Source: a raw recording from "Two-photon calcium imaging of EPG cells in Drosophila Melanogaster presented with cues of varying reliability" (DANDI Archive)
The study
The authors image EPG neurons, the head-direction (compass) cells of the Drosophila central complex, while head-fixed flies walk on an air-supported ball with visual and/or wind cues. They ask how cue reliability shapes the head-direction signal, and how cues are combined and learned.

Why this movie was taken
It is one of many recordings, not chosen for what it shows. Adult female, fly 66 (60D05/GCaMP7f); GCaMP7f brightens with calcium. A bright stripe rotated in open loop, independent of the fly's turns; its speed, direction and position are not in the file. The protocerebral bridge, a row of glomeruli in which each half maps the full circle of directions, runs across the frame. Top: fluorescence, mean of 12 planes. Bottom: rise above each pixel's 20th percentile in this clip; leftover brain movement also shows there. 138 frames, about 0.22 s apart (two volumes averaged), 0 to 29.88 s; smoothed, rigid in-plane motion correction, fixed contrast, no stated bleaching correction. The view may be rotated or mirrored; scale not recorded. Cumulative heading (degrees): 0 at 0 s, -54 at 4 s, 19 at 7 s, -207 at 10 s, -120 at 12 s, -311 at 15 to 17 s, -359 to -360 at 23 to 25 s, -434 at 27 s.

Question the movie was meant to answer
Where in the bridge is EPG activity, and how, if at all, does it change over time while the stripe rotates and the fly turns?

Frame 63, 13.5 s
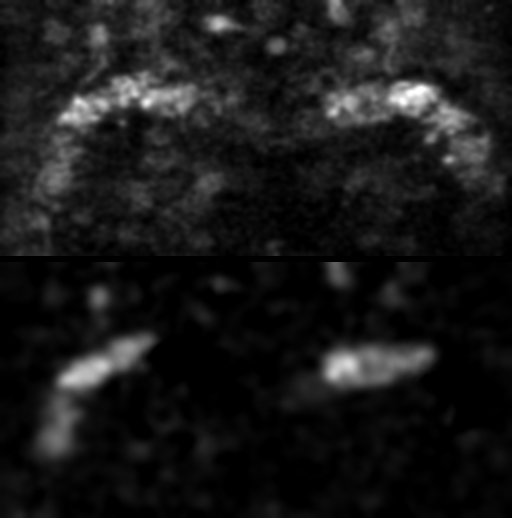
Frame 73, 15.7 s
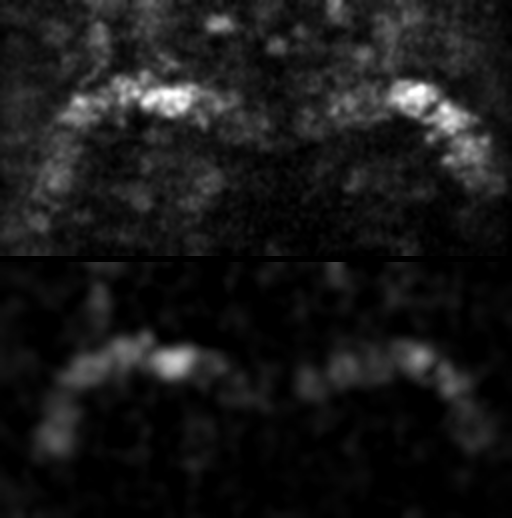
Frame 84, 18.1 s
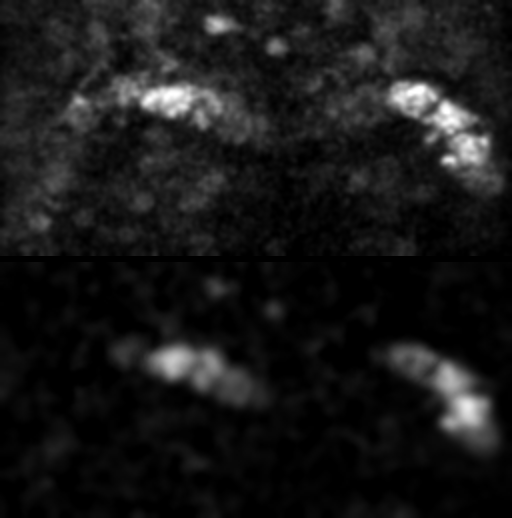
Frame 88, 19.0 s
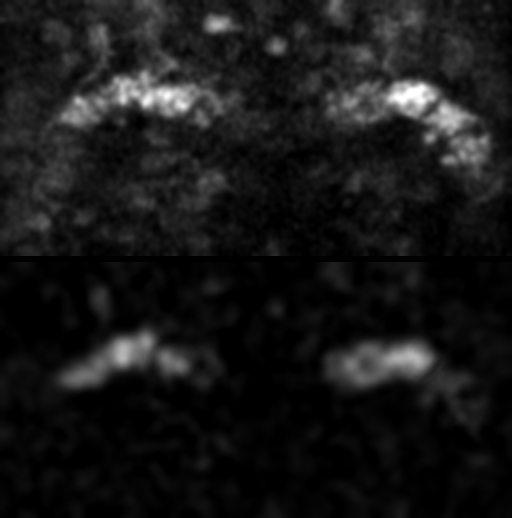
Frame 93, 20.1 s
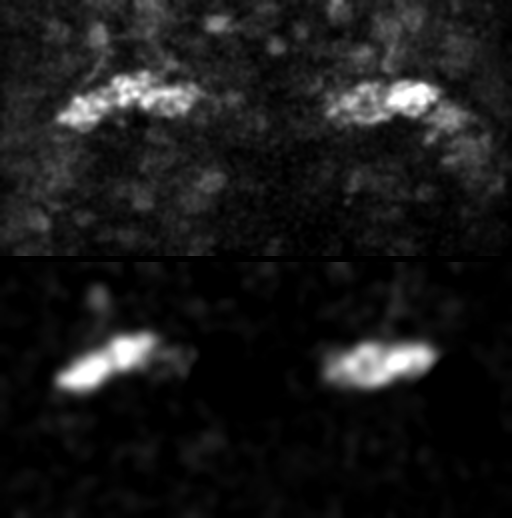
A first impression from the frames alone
The EPG bump alternates between two recurrent stations, roughly every 5 to 6 s per cycle, and leaves the rest of the ring unvisited. Seen: the bump is at A near 13.5-15.3, 19.6-20.3 and 24.6-25.5 s, and at B near 16.1-18.5, 21.4-22.9 and 26.8-29.9 s. It lingers at these two places and passes quickly between them. After about 12.6 s it never again travels through the far-seam glomeruli it crossed earlier. Known: an open-loop stripe turning one way should tend to drag the bump one way, and net turning was listed as flat during several of these moves. Inference: possible causes are a reversing stripe, a stripe that captures the bump only over part of the arena and then loses it, or two preferred compass positions (for example, stripe input biased toward one station and self-motion memory toward the other). The cycle estimate rests on about two and a half cycles, so the rhythm may be chance.

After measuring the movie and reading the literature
Compass swings near a stripe's likely rotation rate
While a stripe circled a walking fly, its compass activity swung back and forth about every 5.5 seconds; the two 'stations' look more like turning points set by the fly's own turns and perhaps the stripe than like special places in the compass, but the stripe's position is not in the file, so the cause is untested.

The alternation is real, but its two ends are not fixed stations, and its cause is untested because the file does not say where the stripe was.

I traced the bridge, folded its two halves onto one circle and tracked the bump. In the late window the bump visits side A three times and side B three times. B is the same place in 3 of 3 visits (255-277 degrees). A is the same place in only 2 of 3; the first visit lies 63-96 degrees away and lights other glomeruli. The rest of the ring is avoided only after about 16 s; over the clip all eight sectors are visited. One of five passages, near 15.7 s, looks like a flip: activity fades at one place and rises across the ring. Averaging two volumes per frame could turn a very fast sweep into this. The others are gradual.

The swing spans the whole clip at about 5.5 s per cycle, equal to 66 degrees per second, in each bridge half alone (65 and 66). The paper's Methods list stripe speeds that include 60, 90 and 180 degrees per second. Three of four other open-loop movies peak at 94, 93 and 190; one does not. The same fly cycles faster in its other trial and does not favour the same places there. That argues against internal stations.

Two tests went against a simple stripe account. In this movie the rhythm is not beyond red noise (p = 0.28). And after the flip, the fly's heading plus a steady drift predicts bump velocity better (0.61) than stripe attraction with heading (0.47). Over the whole clip the order reverses (0.17 against 0.50), and attraction wins in 4 of 5 open-loop movies, but part of its advantage here comes from the flip. The moves toward A happen with almost no net turning, so turning alone leaves a drift unexplained.

I therefore infer, at about 0.55, that the swing is the fly's turns plus partial capture by a stripe near 60 degrees per second. The fitted pull is weaker than the stripe's speed in both movies of this fly and stronger in one movie of another fly that laps. Turning plus an unexplained drift stands at about 0.25.

The nearest paper I opened, PMC9729112, already shows variable hold of an open-loop bar on this bump, and the source paper has a figure on this very stimulus that I could not see. What remains is a one-fly instance of a known contest between vision and self-motion.

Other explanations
1) The fly's own turns, with a steady drift, make the late swing; the stripe is not needed. For: held-out 0.61 in 16-27 s, best of three models there; heading rate itself peaks near 63 deg/s equivalent; the 21.8 s reversal coincides with a heading minimum at 22 s. Against: heading predicts 0.17 in the whole clip and below zero in the other 4 open-loop movies; 100 and 95 deg moves toward A come with net heading of +5 and 0 deg, which leaves the drift unexplained. Turning may follow the stripe. About 0.25.
2) Two internal preferred positions. For: B repeats in 3 of 3 visits; two-station model with heading reaches 0.56 in 16-27 s, but heading alone gives 0.61. Against: A is the same place in 2 of 3 visits, the stations do not recur in the same fly's other trial, and the model predicts 0.14 or less over whole clips in 5 of 5 movies. About 0.07.
3) Chance wandering. For: peak p = 0.28 in this movie. Against: repeats in other movies. About 0.1.
4) Reversing stripe. Against: Methods state rotation at fixed speeds; 1 fly shows steady laps. About 0.02.
5) Stripe invisible over part of the arena: a variant of the main explanation, not separable here.
6) Movement, bleaching, projection or display: not supported; about 0.01.

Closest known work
PMC9729112 (Fisher et al. 2022; opened) is nearest. Same: EPG imaging, bright bar rotated at constant speed in open loop, variable hold of the cue on the bump, measured by mutual information. Differs: ellipsoid body, about 18 deg/s, no swing described in the passages read. What is left as new is only a bounded swing at about one cycle per inferred stripe lap, in one fly.
PMC12321575 (source; opened in part): same stimulus and preparation; the bump follows or ignores a shifted cue according to its weight.
PMC5440168 (Turner-Evans et al. 2017; opened, a check, search for 'open loop' had no match): self-motion integration by the compass circuit, known from its abstract.
PMC12724720 (opened): closed-loop stripe and darkness; not this case.
PMC4704792 and PMC7753972: tried, not in the open collection, unread.

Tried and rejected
Fourier phase unwrapping gave false net drift through low-amplitude flips; the smooth tracker replaced it but underfollows rec_15982056 and forces a path through the 15.7 s flip, so net rotations are not used. Purely periodic velocity models gave misleading optima (21 or 53 deg/s). Against my reading: red-noise p = 0.28 here; attraction p = 0.115 with speed free; attraction loses to heading in 16-27 s and is near zero in 0-15.4 s; no fit in rec_15982067; speed alignment p = 0.56 with all five movies; fitted heading gain changes from -0.58 to -1.45 between parts of this clip and even reverses sign in rec_15982056 and rec_15982067; stripe direction unsettled; closed-loop control coarse.

